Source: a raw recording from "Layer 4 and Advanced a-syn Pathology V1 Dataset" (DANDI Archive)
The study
Alpha-synuclein preformed fibrils, which seed Lewy-like aggregates, were injected into mouse primary visual cortex (V1). Neuronal calcium was then imaged in vivo, in layer 4 at 3-6 months after injection and, in another mouse line, at a later stage of pathology.

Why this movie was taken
It is one of many runs collected to follow V1 activity; it was not chosen for what it shows and may be uneventful. Live Scnn1a-Cre:GCaMP8s mouse 1095, 6 months after injection; the file does not say whether it received fibrils or was a control. The run is labelled DG, read as drifting gratings; stimulus times are not stored. Two-photon imaging of GCaMP8s, mainly in layer 4 excitatory neurons, brighter when they fire; aggregates are not labelled. Left: fluorescence, fixed contrast. Right: dF/F of the same field against each pixel's 30th percentile in this clip, 0% (black) to +104% (white); fine speckle is noise, embossed edges are tissue motion. Raw rate 10 Hz, 4 frames averaged, so 0.4 s per frame; 150 frames, 0-59.6 s, excerpted from raw frames 256-855 of 1500, so 0 s is not the run's start. Frames rigidly aligned and smoothed; bleaching uncorrected. Spatial scale not recorded; the picture may be rotated or mirrored.

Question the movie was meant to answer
Which cells, if any, change in GCaMP8s fluorescence during the run, when, and is any change shared across the field?

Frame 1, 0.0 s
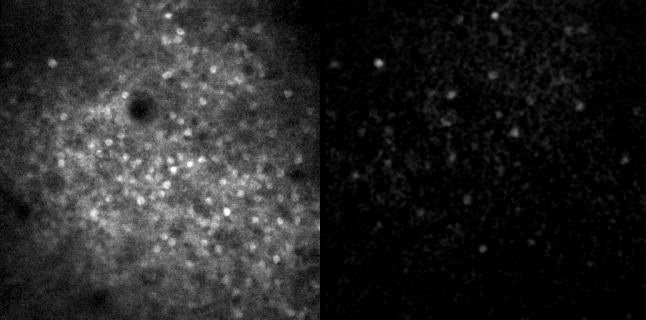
Layer 4 excitatory neurons of primary visual cortex, the main cortical recipients of thalamic visual input, fill this field as small, densely packed somata embedded in GCaMP8s-labelled neuropil. When such a neuron spikes, calcium enters through voltage-gated channels, binds the sensor and raises its fluorescence, which falls as calcium is buffered and pumped out. The round, unlabelled gap among the cells is probably a penetrating blood vessel in cross-section.

In healthy V1, drifting gratings recruit subsets of neurons tuned to orientation and direction. The study asks whether alpha-synuclein pathology alters such activity, but neither this animal's treatment nor the stimulus timing is known, so no response can yet be tied to a grating or to disease.

At this moment activity is sparse: roughly a dozen scattered somata stand above their own baselines, most strongly one near the field's edge on the vessel side and one at the upper margin, each about 60% up, while most neighbours are quiet. Resting brightness is a poor guide to firing, since the brightest soma, in the lower part of the labelled patch, shows no dF/F rise; its brightness probably reflects high sensor expression or resting calcium. Nothing indicates a field-wide event, and one frame cannot show whether the active cells are rising or decaying.

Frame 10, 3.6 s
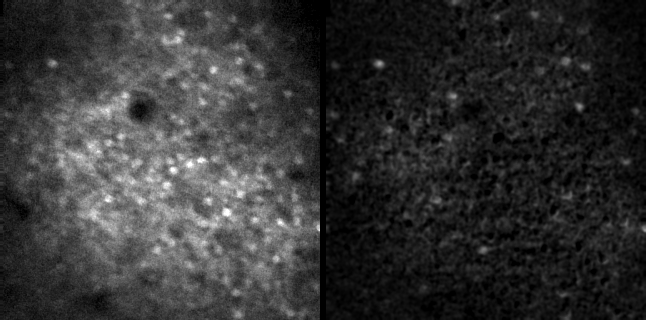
Individual layer 4 neurons are firing on their own schedules rather than as one population. The neuron on the vessel side of the field and one at the upper margin stay 55-80% above baseline until movement intervenes, and a lower-field neuron also holds up. In mouse V1, GCaMP8s fluorescence falls by half in a median of 0.14 s after a visual response ends (PMC10060165), so these cells are probably firing repeatedly. A neuron on the opposite flank climbs to about 70% within 0.8-1.2 s and stays near there until about 2.8 s before easing, while the soma bordering the vessel, about 40% up at first, rises clearly between 1.6 and 2.4 s and is still high at 3.2 s. A few neighbours rise more weakly around 2.4 s, which could reflect shared input, but most cells do not join.

The change at 3.6 s is mostly tissue movement. Somata across the field blur or fade together, losing about a fifth of their sharpness, and dF/F becomes a mesh of dark cell-sized holes, as if the cells had slipped partly out of the focal plane, perhaps because the mouse moved. Neither the diffuse dF/F lift nor the newly bright somata can therefore be read as firing, nor the vessel-side soma's dimming as calcium clearance.

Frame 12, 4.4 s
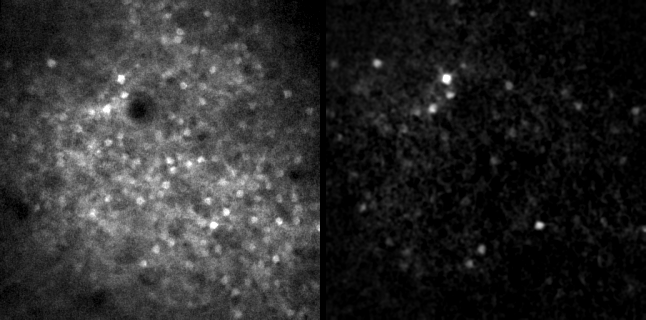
A small group of layer 4 neurons beside the vessel fires at nearly the same time. Once the tissue settles back into focus, the diffuse dF/F lift and dark cell-shaped holes fade, supporting the reading of 3.6 s as movement. The soma just beyond the vessel-border cell is faint at 4.0 s and by 4.4 s is the strongest in the field, at or near the top of the dF/F scale. Another neighbour rises with it, while the border cell, already active, stays up. Refocusing may contribute, but most other somata sharpen without such a gain, so a burst of spikes is more likely. Shared thalamic or recurrent input could link these neighbours, though a grating cannot be inferred.

In the lower patch, a soma beside the persistently bright cell starts earlier, by 4.0 s, and strengthens; two more remain modestly active below it. The vessel-side edge neuron is still above baseline but weaker. Recruitment is local and staggered, not field-wide.

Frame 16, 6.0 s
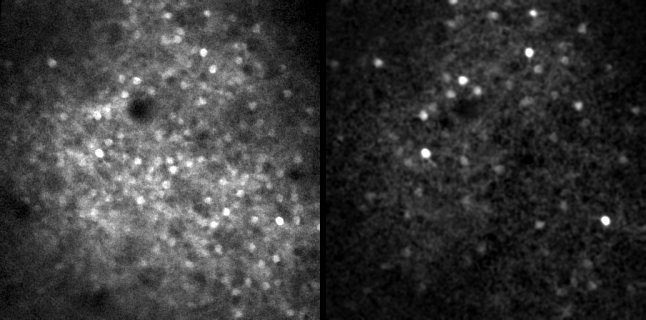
Layer 4 activity passes from one small ensemble to another, with a lull between. The group beside the vessel fades from 4.4 to 5.2 s, as does the lower-patch neuron, as expected when spiking slows and calcium is cleared. By 5.2 s most of the field is near baseline, although two neurons at the upper margin have been up since 4.8 s and the vessel-side edge neuron persists.

Between 5.2 and 5.6 s, widely separated neurons brighten within about one frame: one below the vessel group, one near the opposite lower flank and one in the upper field, each reaching the top of the dF/F scale or nearly so. By 6.0 s different neurons around the vessel have joined, next to the fading ones. The neuropil lifts by over 10% while somata stay countable. Synaptic and axonal calcium probably contributes, but the lift is not specific to labelled processes: the faint light over the vessel lumen and the dim field margin rises in the same proportion, so out-of-focus light or overall brightness is included in it.

This near-synchrony suggests shared drive, perhaps a new grating or a change in arousal, but most somata still do not join.

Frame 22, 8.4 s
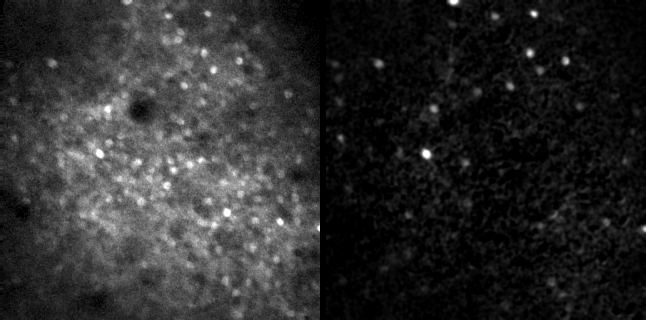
The ensemble recruited near 6 s breaks up at different rates, and a smaller set of layer 4 neurons then takes over. The lower-flank neuron declines over more than 2 s, from the top of the dF/F scale to about 40% at 8.4 s with a plateau near 75% on the way. That is far slower than GCaMP8s decay, so its firing probably slows rather than stops. In the vessel group, one soma is already falling at 6.4 s as its neighbour peaks. The upper-field neuron stays near the top of the scale throughout, too long for a single burst with this sensor, so it is probably still firing.

Around 7.6 s one of the vessel-side neurons that fired at 4.4 s fires again, peaking by 8.0 s, and another beyond the vessel rises with it. The neuron below the vessel group eases only by about a fifth at 6.8-7.6 s and is back at the top of the scale by 8.4 s, which suggests sustained firing with a brief slackening.

The neuropil falls after 6.4 s, partly recovers at 7.6-8.0 s and drops again. That may reflect fluctuating shared input, but somata lose some sharpness around 6.8-7.2 s and again at 8.4 s, with an embossed texture, so tissue movement contributes.

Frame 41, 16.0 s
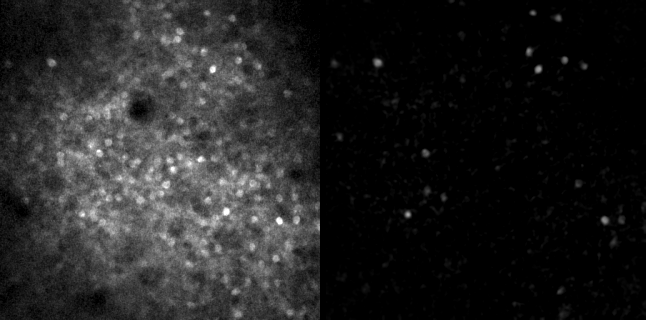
A few layer 4 neurons now hold activity for seconds, then the field quiets. The neuron below the vessel group stays near the top of the dF/F scale until about 14 s, is weaker by 14.8 s and modest at 16.0 s. Since GCaMP8s signals fade quickly, that plateau implies sustained firing, with the decline marking slower spiking. A neuron cut by the upper edge of the field is equally strong until about 12 s, and the lower-flank neuron persists at a lower level, near 35-65%, to the end.

In the upper field, two neurons stay elevated throughout, dipping near 12.0 s and strengthening again by 13.6 s, when a third neighbour joins them. A soma between them does the reverse, rising at 12.0-12.8 s and again near 15.6 s when they are weaker. They may receive differently tuned inputs, although small focal shifts could also exchange brightness between neighbours. Another upper neuron flares only around 12.0 s.

By 16.0 s the weak neuropil lift seen at 14.8 s has gone, and neuropil, quiet somata and the vessel lumen have all dropped together by a few percent within one frame, while somata remain fully sharp. Reduced shared synaptic drive is plausible; a change in focus is less so. The vessel-side edge neuron holds its level, so the quieting is not universal.

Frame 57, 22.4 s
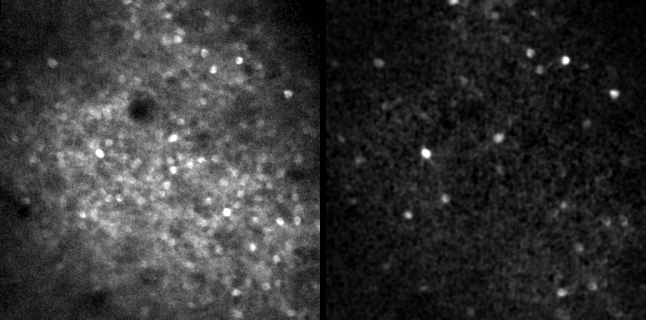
Layer 4 goes through a lull, then a sparse, dispersed set of neurons fires again. From 17.2 to 20.4 s few somata stand out: the vessel-side edge neuron weakens, and the pair below the vessel group largely fades, consistent with slower spiking and calcium clearance. Upper-field neurons partly recover at 18.0 s before weakening, so the quiet is not complete.

The neuron below the vessel group, active since before this interval, falls to near baseline, reappears faintly at 20.4 s, then climbs through 21.2 s to the top of the dF/F scale by 22.0-22.4 s, indicating renewed and probably intensifying spiking. A far-flank neuron and another in mid-field also brighten by 21.2 s; an upper-field neuron surges by 22.4 s. This clustered timing suggests shared drive, possibly a returning preferred grating, but most cells stay out.

The diffuse lift is one-sided at 19.2-20.4 s, which a uniform brightness change cannot explain, and broader at 22.4 s. It may be neuropil activity; a slight softening of the somata at 22.4 s leaves a small focal shift possible there.

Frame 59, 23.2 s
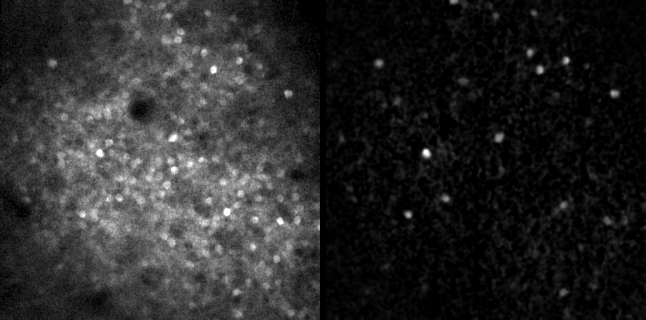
The layer 4 ensemble that formed near 22.4 s is dispersing, with its members falling out of step rather than shutting off together. In the upper field, the neuron that surged at 22.4 s fades steadily, its neighbour peaks at 22.8 s and then weakens, and a third beside them is strongest at 23.2 s. Such opposite changes among close neighbours are hard to explain by a uniform brightness change and suggest staggered spiking, perhaps from different inputs or tuning, although small focal shifts remain possible.

The far-flank neuron and several lower-field neurons also dim, consistent with slower firing and calcium clearance. The neuron below the vessel group stays high, easing only slightly by 23.2 s, so it is probably still spiking, while the vessel-side edge neuron strengthens.

The diffuse lift is largely gone by 22.8 s, although the active somata remain sharp. Falling shared synaptic drive could explain this, but tissue settling after movement may contribute.

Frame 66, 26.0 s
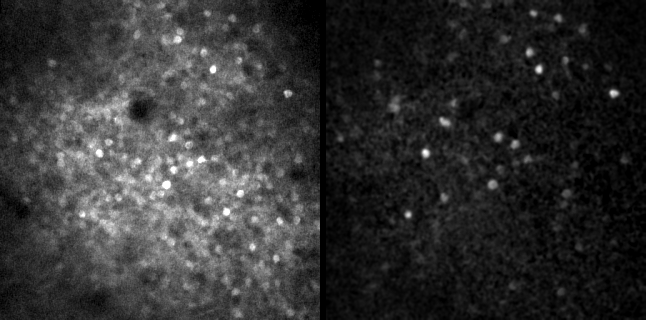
Layer 4 activity is reorganising, with a new local group building while a few neurons keep firing. Between 24.0 and 24.8 s, an elongated source (possibly two touching cells) near the vessel and a soma farther into mid-field brighten. Another mid-field neuron begins as a faint ring, as expected for cytosolic GCaMP8s kept out of the nucleus, and strengthens through 25.6-26.0 s; a fainter neighbour follows from about 25.2 s. This build-up over a second or more suggests staggered recruitment by shared input, possibly a newly preferred grating.

The neuron below the vessel group stays high, easing only by 26.0 s, and the far-flank neuron strengthens by 24.0 s and holds; both are probably still spiking. The vessel-side edge neuron fades. One upper-field neuron climbs to a plateau as two close neighbours weaken, and one of those later recovers, again showing independent timing.

A weak diffuse lift from 24.0 s could be neuropil activity or slight focal drift, but somata stay sharp and most do not join.

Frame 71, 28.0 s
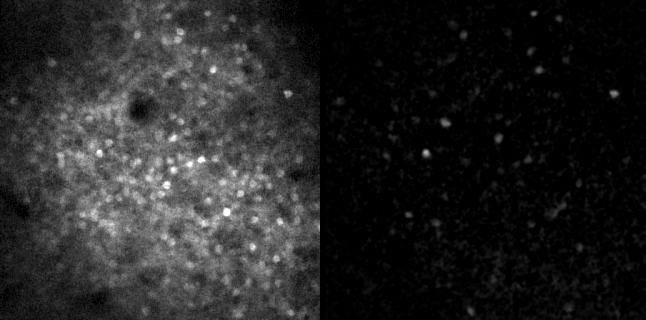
The mid-field layer 4 ensemble is coming apart cell by cell. One of its neurons falls by a third at 26.4 s and is nearly lost by 26.8-27.2 s, a decline slower than GCaMP8s decay, so its spiking probably tapers off. A second, just below it, fades steadily to near baseline by 27.6 s. Their neighbour instead holds until 27.2 s before weakening, and the elongated source near the vessel outlasts most of the group. An upper-field neuron stays high until about 26.8-27.2 s, then declines, while the far-flank neuron has been easing steadily and continues down to about half the scale. The neuron below the vessel group dips near 26.8-27.2 s but remains the strongest at 28.0 s, suggesting continued spiking. At the vessel-side border a different soma from the early edge neuron rises briefly near 26.8-27.2 s; the early edge neuron itself sinks to baseline for the first time since 0 s.

At 28.0 s the diffuse dF/F collapses within one frame, leaving a trace in the lower field, and active somata dim with it. GCaMP8s is fast enough for falling neuropil drive to do this, and the somata remain fully sharp, but a slight focal shift cannot be excluded.

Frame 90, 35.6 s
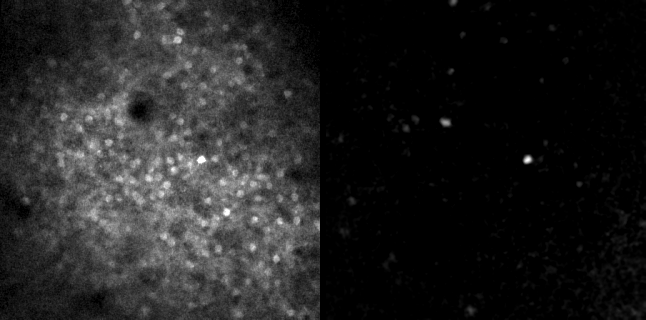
Layer 4 passes through a lull, then a new set of neurons takes over in sequence. By 29.2 s the long-active neuron below the vessel group has almost faded and the far-flank neuron is near baseline, as expected when spiking stops and calcium is cleared.

The persistently bright soma in the lower patch then rises from about 15% to 70% between 29.6 and 30.4 s and decays over the next 2 s, so its high resting brightness does not mean it is silent. The diffuse lift is confined to the same lower region while the opposite side stays below baseline, so this looks like local neuropil recruitment rather than a uniform brightness change, though uneven focal drift remains possible.

A flank neuron beyond it climbs from 30.8 s, is strong by 32.0 s, stays high at 33.2 s and is nearly quiet by 35.6 s. At 32.4 s everything, including the vessel lumen, dims by over 10% for a single frame with no loss of sharpness; that frame exaggerates the lull. By 33.2 s a mid-field neuron, an upper-field pair and the elongated source near the vessel are also active. This clustering across separated cells suggests shared drive, possibly a new grating. The mid-field neuron stays at the top of the scale through 34.4 s and, like the vessel source, is still active at 35.6 s, probably still spiking, while the upper pair fades. The neuropil lift largely disappears, through weaker input or slight refocusing.

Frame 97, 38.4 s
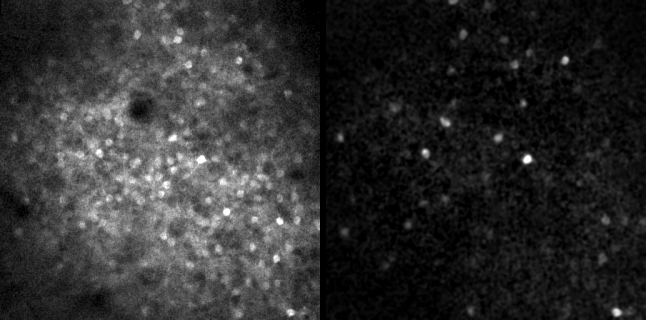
Layer 4 moves from a near-silent state carried by two persistent sources to a broader, dispersed ensemble. Through 36.4 s only the mid-field neuron and the elongated source near the vessel stand out clearly, while a neuron on the mid-field cell's far flank, the one that fired at 32-33 s, gives a brief transient, rising at 36.0-36.4 s and fading from 36.8 s as calcium is cleared. The mid-field neuron strengthens to the top of the dF/F scale and holds there, so it is probably still spiking.

Between 36.8 and 37.6 s, widely separated neurons rise together: in the upper field, at the vessel-side edge, between the vessel and mid-field, and at the far lower corner. This suggests shared drive, possibly a new grating or arousal. Recruitment then continues cell by cell: one soma below the vessel climbs through 38.4 s, and on the lower flank one neuron fades as its neighbour strengthens.

The neuropil lifts too, by about 10% from its low at 36 s, while somata stay sharp, consistent with synaptic input, although the vessel lumen brightens with it. Most somata still do not join.

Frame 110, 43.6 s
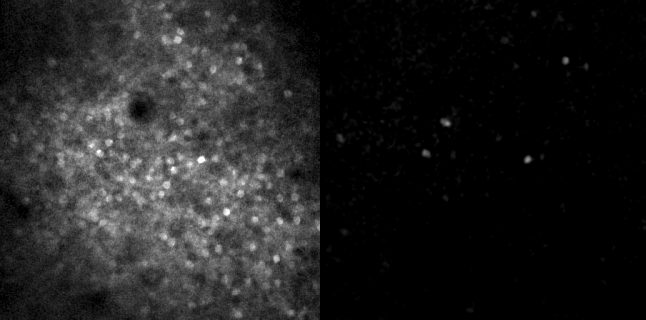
The broad layer 4 ensemble shrinks to a few neurons, with some members dropping out while others keep firing. The far lower-corner neuron falls sharply by 39.2 s and is almost gone by 40.0 s, as expected when spiking stops and calcium is cleared. The mid-field neuron and the elongated source near the vessel stay up throughout, too long for a single burst, although the mid-field cell weakens by 43.6 s. Its close neighbour joins at 40.0 s, is clearest at 41.6-42.4 s and then fades.

The strongest upper-field neuron nearly falls silent by 40.8 s, then flares to about 90% at 42.4 s, suggesting renewed spiking. The neuron between the vessel and mid-field is largely lost by 43.6 s, whereas the one below the vessel, almost quiet at 40.4 s, flares near 41.2 s and is still up at 43.6 s, so firing remains independent.

The diffuse signal collapses by 39.2 s, jumps for one frame at 42.4 s, as the upper-field neuron flares, and is lowest at 43.6 s. Somata stay sharp throughout, so fluctuating neuropil input is plausible, though the vessel lumen follows it and a small focal shift could exaggerate the final somatic dimming. The lows at 32.4, 36, 39.2 and 43.6 s are roughly 4 s apart, which hints at a repeating drive.

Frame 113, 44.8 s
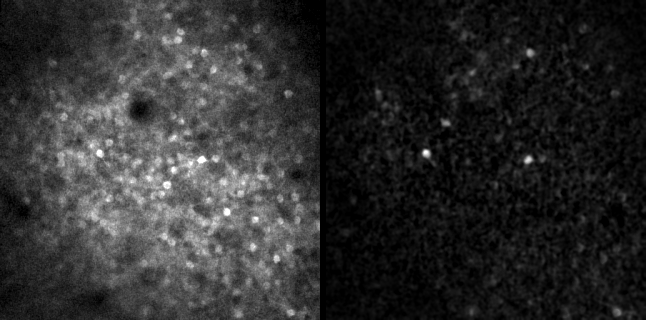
One layer 4 neuron intensifies its firing while a sparse new group begins to form around it. The neuron below the vessel, modest at 43.6-44.0 s, climbs through 44.4 s to near the top of the dF/F scale by 44.8 s, as expected when spikes come faster than calcium is cleared. A thin process appears beside its soma as it brightens. This is probably a proximal dendrite filling with calcium from back-propagating spikes, though a neighbouring neurite is possible.

The mid-field neuron also strengthens by 44.8 s. In the upper field, the neuron prominent at 43.6 s fades as a different one flares at 44.8 s, and the far lower-corner neuron faintly returns.

The neuropil lifts gradually from 44.0 s while somata stay sharp and in register, consistent with rising shared synaptic input. Out-of-focus light from above and below is part of this signal, so it cannot be assigned to this plane alone.

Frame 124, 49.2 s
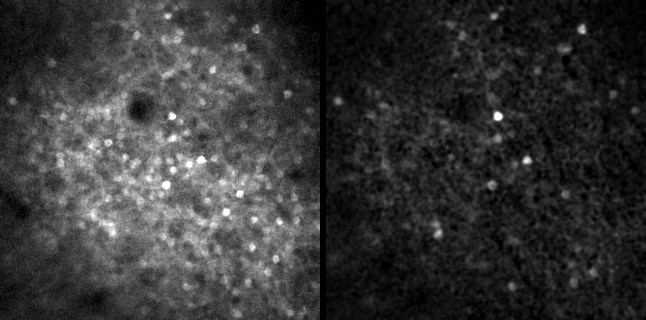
Layer 4 passes from one small ensemble through a lull into a new, widely scattered one. The neuron below the vessel falls from its peak to about 55% by 45.6-46.0 s and reaches baseline only after 47 s. That is much slower than GCaMP8s decay, so its firing probably slows rather than stops at once. Its thin process is lost sooner, which fits a dendrite of that cell but does not prove it. The mid-field neuron is at or near the top of the dF/F scale until 46.8 s, drops to about half at 47.6-48.0 s and recovers by 48.4 s. Two neighbours join by 46.4 s, then weaken, a vessel-side neuron flares near 46 s, and the elongated source near the vessel fades.

The diffuse dF/F collapses by 47.6 s, first on the far flank, about 4 s after the low at 43.6 s. Weaker neuropil input or focal drift could explain this, but somata stay sharp.

From 48.0 s, widely separated neurons rise with the diffuse signal: a lower-patch pair, upper-margin and edge neurons first, then by 48.4 s a soma beside the vessel. This is one of the broadest somatic onsets of the clip so far and suggests shared drive, possibly a new grating. By 48.8-49.2 s the vessel-flank soma is at the top of the scale and an upper-corner neuron flares as the lower-patch pair weakens. The neuropil lift may be synaptic, though a dark, cell-sized hole leaves movement possible.

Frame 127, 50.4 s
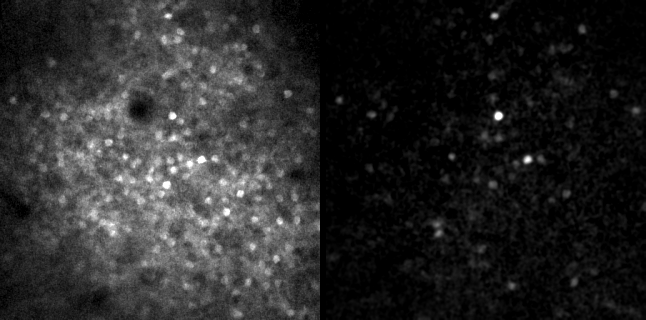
The layer 4 ensemble narrows to a few persistent neurons as shorter responses fade. The vessel-flank soma stays at the top of the dF/F scale through 50.4 s and the mid-field neuron remains strong, clearest at 50.0 s. Both outlast a single brief burst, so they are probably still spiking. The upper-corner neuron that flared at 49.2 s instead fades stepwise, as firing slows and calcium is cleared.

Recruitment has not ended: an upper-margin neuron strengthens by 49.6-50.0 s, and weaker somata appear beside the mid-field cell and below the vessel. A mid-field soma that was active near 26 s, and is also bright at rest, climbs to about 65% at 50.0 s and then falls by half. The persistently bright soma of the lower patch stays silent. Their staggered onsets again suggest individual tuning or local input rather than one common event.

The diffuse lift eases at 50.0 s and collapses over the upper and vessel side by 50.4 s while somata stay sharp. Neuropil input may be falling, but a small focal shift could add to the drop and to the dimming of weaker cells.

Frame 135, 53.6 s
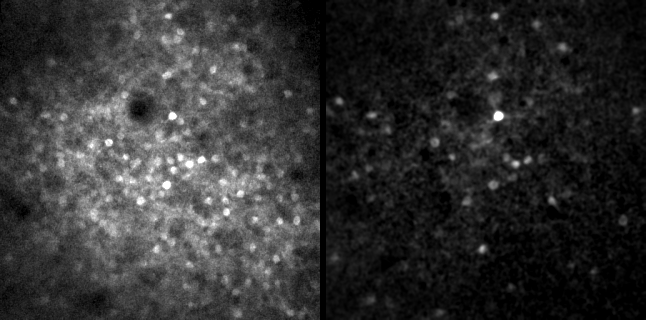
Layer 4 narrows to almost one active neuron, then a scattered set of cells is recruited around it. The vessel-flank soma stays at the top of the dF/F scale throughout. Active since 48.4 s, it is probably still spiking. The mid-field neuron is strong at 50.8 s but falls sharply by 51.6 s, and the lower-patch pair fades to near baseline by 52.4 s, as expected when firing stops and calcium is cleared. The elongated source near the vessel, almost silent at 50.4 s, returns by 51.2-52.0 s and stays moderately up.

Recruitment resumes by 52.4 s with a lower-field neuron and a close neighbour of the mid-field cell, which overtakes it by 52.8 s. The bright-at-rest mid-field soma that was up at 50.0 s follows, then upper-field neurons and a ring-shaped soma below the vessel by 53.6 s, the ring again fitting cytosolic sensor kept out of the nucleus. These staggered onsets fit rising shared drive, possibly a new grating, acting on differently tuned cells.

The neuropil collapses and recovers in parallel. Its low at 51.6-52.0 s again follows the last one, at 47.6 s, by about 4 s and somata stay sharp, so a repeating drive is more likely than chance focal shifts, although the vessel lumen brightens and dims with the tissue.

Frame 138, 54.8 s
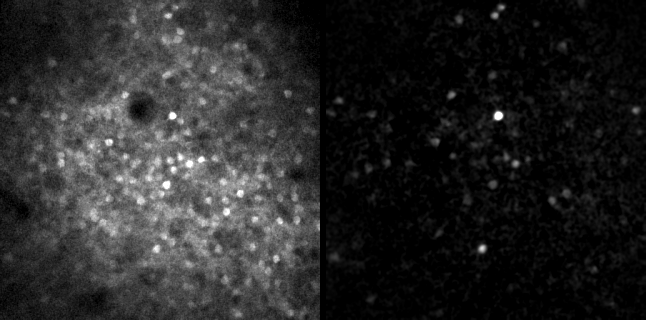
Layer 4 recruitment crests near 54.0 s, then thins to a few persistent neurons while a few late ones join. The vessel-flank soma stays at the top of the dF/F scale, where further changes in its firing would be hidden, and the lower-field neuron also stays strong. Both are probably still spiking. The bright-at-rest mid-field soma peaks at about 80% at 54.0 s and weakens, as do the mid-field cell and its close neighbours, consistent with slower firing and calcium clearance. The ring-shaped soma below the vessel peaks with them at 54.0 s and has lost half its signal by 54.8 s. The persistently bright lower-patch soma takes no part.

A soma bordering the vessel rises by 54.0 s and remains clear at 54.8 s. In the upper margin, a second neuron flares beside an active one by 54.4 s and another joins nearby; a flank neuron appears by 54.8 s. These late onsets argue against a uniform shutdown.

The diffuse lift peaks at 54.0 s and collapses by 54.8 s while somata stay sharp. Neuropil drive may be falling, but a small focal shift could contribute and exaggerate the somatic dimming.

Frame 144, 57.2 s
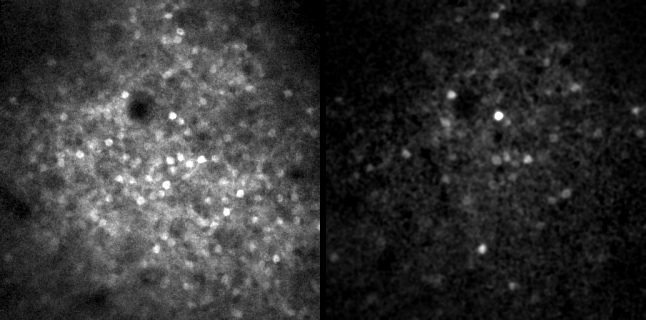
Layer 4 thins to a few persistently active neurons, then begins to recruit another small ensemble. The vessel-flank soma stays at the top of the dF/F scale, now for nearly 9 s, and the vessel-border and lower-field neurons also remain clear, so all three are probably still spiking. The active upper-margin neurons dim by about half at 56.0-56.4 s, partly with the whole field, and the stronger one has recovered by 57.2 s.

Within the mid-field cluster, activity changes hands: one soma weakens after 55.6 s, while its close neighbour, the mid-field neuron that was active from 33 to 51 s, is faint at 56.0 s and climbs to about two-thirds of the scale at 57.2 s, when others join. The elongated source beside the vessel returns from 56.4 s, and a flank neuron follows at 56.8-57.2 s. These opposite, staggered changes suggest differently tuned cells or local inputs.

The diffuse signal is low at 56.0-56.8 s, about 4 s after the previous low, and jumps at 57.2 s in neuropil, quiet somata and vessel lumen alike, while somata stay sharp. Rising shared synaptic drive, possibly a new grating, fits this timing and the simultaneous somatic recruitment. The one-frame onset and small dark holes leave movement possible.

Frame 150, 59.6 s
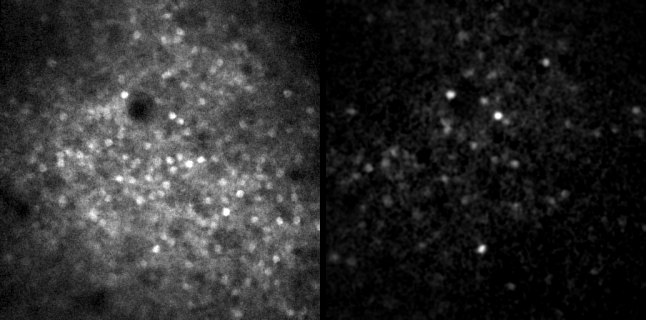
Layer 4 adds one last scatter of responses to its persistent core, then thins partly. An upper-field neuron flares within a frame at 57.6 s, stays at the top of the dF/F scale through 58.4 s and is still about 60% up at 59.6 s. That is far slower than GCaMP8s decay, so it is probably still firing at a falling rate. A soma beside the vessel joins at 57.6 s and holds near 50%. The vessel-flank soma's immediate neighbour rises at 58.0-58.4 s and drops by half at 58.8 s. In the mid-field cluster, the leading soma weakens while a neighbour outlasts it.

The vessel-border and lower-field neurons stay strong, so they are probably still spiking. The vessel-flank soma, up for about 11 s, remains at the top of the scale.

The diffuse lift falls after 58.0 s, most in the lower field, but is not gone by 59.6 s; weaker synaptic drive or focal drift could explain this.

Across the clip, small, changing subsets of cells fire, some with clustered onsets, but no somatic response is shared by the whole field. The diffuse signal is shared, and it and the somatic onsets recur about every 4 s, clearest in the second half. A repeating grating is a plausible cause, but no change can be assigned to a particular grating or to pathology.

